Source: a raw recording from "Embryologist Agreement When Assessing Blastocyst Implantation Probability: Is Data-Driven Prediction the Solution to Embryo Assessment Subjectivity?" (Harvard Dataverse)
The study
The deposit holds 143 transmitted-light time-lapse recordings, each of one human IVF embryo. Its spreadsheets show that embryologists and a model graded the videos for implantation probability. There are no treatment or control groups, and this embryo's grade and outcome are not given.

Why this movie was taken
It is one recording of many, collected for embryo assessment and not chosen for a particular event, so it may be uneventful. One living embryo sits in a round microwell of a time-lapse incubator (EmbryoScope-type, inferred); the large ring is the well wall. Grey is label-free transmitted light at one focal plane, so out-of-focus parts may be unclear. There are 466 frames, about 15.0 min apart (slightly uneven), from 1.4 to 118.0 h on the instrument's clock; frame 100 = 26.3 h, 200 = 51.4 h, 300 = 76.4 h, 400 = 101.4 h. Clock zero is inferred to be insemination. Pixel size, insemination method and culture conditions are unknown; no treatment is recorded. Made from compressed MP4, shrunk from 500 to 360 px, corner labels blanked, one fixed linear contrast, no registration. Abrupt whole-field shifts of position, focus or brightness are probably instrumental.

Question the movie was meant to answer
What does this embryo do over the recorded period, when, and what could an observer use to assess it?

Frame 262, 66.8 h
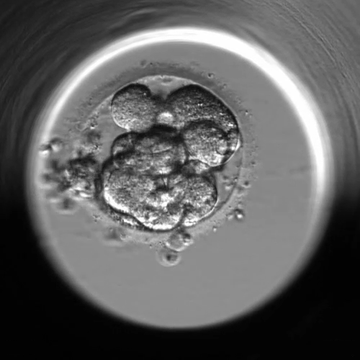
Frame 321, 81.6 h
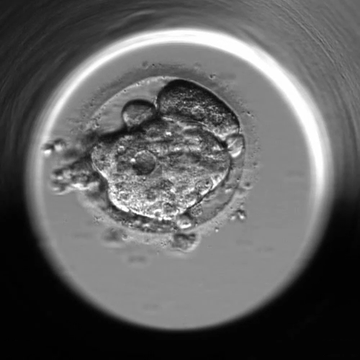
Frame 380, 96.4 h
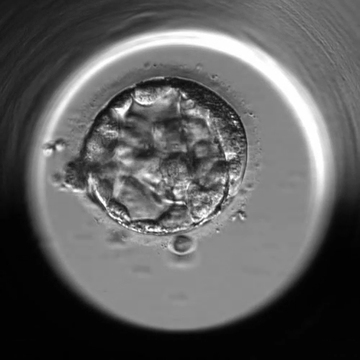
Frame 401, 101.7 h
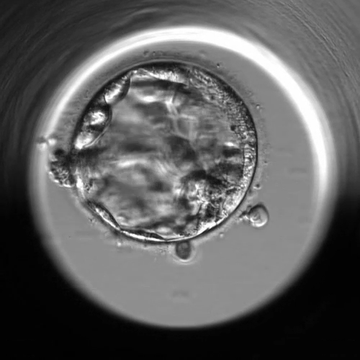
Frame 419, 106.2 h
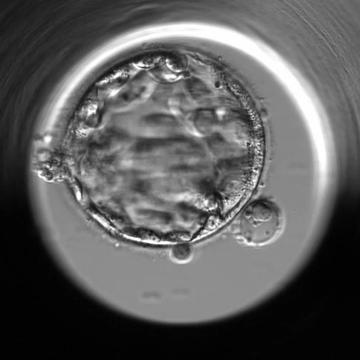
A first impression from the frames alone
An excluded cell stays coherent for about two days without visible division or lysis. After the rounding near 62-63 h with no visible furrow, this cell stays large, evenly granular and smooth-edged beside a compacting and cavitating embryo. It is squeezed to a crescent by 97-106 h, is thick again at 110.7 h, rounds at the 114 h collapse and spreads again. Retained volume and reversible shape suggest an intact membrane and arrest rather than early death. Darker, more compartmented contents at 110.7-111.2 h may mark late fragmentation. Cell exclusion is known. A single large arrested cell followed back to a specific apparent mitotic failure is much less often seen directly.

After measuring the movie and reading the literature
Left-out embryo cell persists beside a growing blastocyst
In one embryo, a large grainy cell rounded up at about 63 hours without a visible split, was left out when the embryo compacted, and could be followed as a flattened body under the shell until about 118 hours, but the images cannot show that it never divided or that it kept its volume.

Limits first. This is one cell in one embryo, seen in one focal plane. There is no nuclear marker, focal stack or viability stain, so whether the cell never divided, was arrested or kept an intact membrane is untested. The measurement meant to show retained volume came out against it.

Human morulae often leave blastomeres out of compaction. Here an upper-right blastomere abruptly rounds at about 62.6 h (frame 244; fitted radius 33-37 px) and flattens again by about 64-65 h. No furrow is seen, whereas 2 of 2 neighbours cleave visibly in the same view, at 257-258 and 261-262. A lens beneath the cell resembles a daughter but predates the rounding, so it is read as an overlap with another blastomere.

The morula compacts without the cell. Its border along the zona is unbroken on a kymograph to about frame 390; it lies outside the morula to 366 and becomes a crescent as the cavity grows. Later a thin line, read as trophectoderm, covers its inner face, though none is seen at 400-424. The body thickens at 427-430, during a small contraction, appears rounded at the collapse at 450, and spreads again. No lysis is seen to 118 h.

Against the first reading, projected area falls from about 3850 to 2000-2500 px2 in the compaction period. A hand-set circle at the collapse gives about 0.4 of the earlier volume, but the automatic fit there was unstable. Projection could produce the whole area change, if the cell spread in depth, and could equally hide a division along the optical axis. I put hidden division at about 35% and an uncleaved, excluded cell at about 50%. The later thickening could be rotation or focus. Texture does not distinguish the cell from the morula. Late fragmentation cannot be judged. That the cell skipped an earlier cleavage is only weakly suggested: it is clearly larger than one neighbour, not firmly larger than the other.

Exclusion is ordinary: all 3 other movies show excluded material, and 1 of 3 has a similar crescent; none was traced back to a mitosis. In print, 83 of 281 morulae excluded cells that stayed separate (PMC9883889). The nearest opened paper, PMC5575028, linked excluded cells by time-lapse to a late tripolar mitosis, with genotypes. What remains is one continuous shape history. Mitotic failure as the cause of exclusion is not shown. The source paper could not be read, and its record mentions no such event. Focal stacks, and recovery of the body for DNA and viability staining, would decide.

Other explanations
(a) Hidden division after 250, leaving one excluded daughter and one in the embryo: about 35%. For: area loss, 450 circle, vacuole position after 258. Against: the cell's bright lower edge continues through 257-259 while the bottom-right cell has visibly divided and can supply the new cell; a round vacuole-like body lies in the crescent tail at 374-378.
(b) The later body is, or includes, another cell, such as the left cell's second daughter, which lies at the excluded cell's left margin from 262: about 10%. Against: its bright vacuole moves into the morula by 291-303, and the zona-side border is continuous.
(c) Rejoined the trophectoderm late: about 10%, overlapping the others. For: no separate inner layer seen at 400-424. Against: inner-face line at 434-449; at 427 paler inner cells retract while the granular band stays on the zona.
(d) The thickening at 427-434 is rotation or focus change, not rounding of the cell: about even; it coincides with a contraction.
(e) Late death or fragmentation: cannot tell.
(f) The cell skipped the previous cleavage: about 30%, weak. By eye it is already about 70 px tall at frame 180. Its r of 33-37 px gives 1.8-2.9 times the left neighbour's volume (r 26-27, not fully rounded) but only 1.1-2.3 times the bottom-right cell's (r 28-32), so the second neighbour does not support it firmly.

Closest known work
Nearest opened: PMC5575028 (passages). Same: cells excluded from blastocysts linked back by time-lapse to an abnormal mitosis (one late tripolar mitosis matched several excluded cells; 11 cells from 7 blastocysts sampled, 9 with detectable DNA). Differs: genotyped, several cells, tripolar division; here one cell, no visible cleavage, no genotype. Left as new: only the continuous shape history of one such cell through expansion and collapse.
PMC9883889 (passages opened): partial compaction with exclusion in 83 of 281 morulae; 41 of 153 partially compacting embryos had one excluded cell, and such cells 'remain distinct' into blastocyst development. Same: the persistence reported here. Differs: no single-cell mitotic history in the passages read.
PMC10310642 (passages opened): arrested cells/debris sequenced, 18 of 21 abnormal; no cell history in the passages read.
Not opened, search openings only: PMC7539487 (expelled blastomeres as debris), PMC10772106 (incomplete compaction and ploidy), PMC10544495 (aneuploidy and arrest).

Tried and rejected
A texture map could not segment the cell: the whole embryo is granular, with directional shading. Automatic circle fitting worked on rounded cells but failed at 450-451, and its control daughter came out at about 0.6 rather than 0.5 of the mother's volume (r 22-23 against 26-27), so size ratios carry at least that error. Reading the lower lens as a daughter was not favoured because it predates the rounding. 'Retained volume' was tested and came out against. Per-frame area, tracing of blastomere sizes from frame 170 to 250, and a search for uncleaved rounding in the other movies were not done, as calls ran out. Searches found no closer single-cell history than those listed.

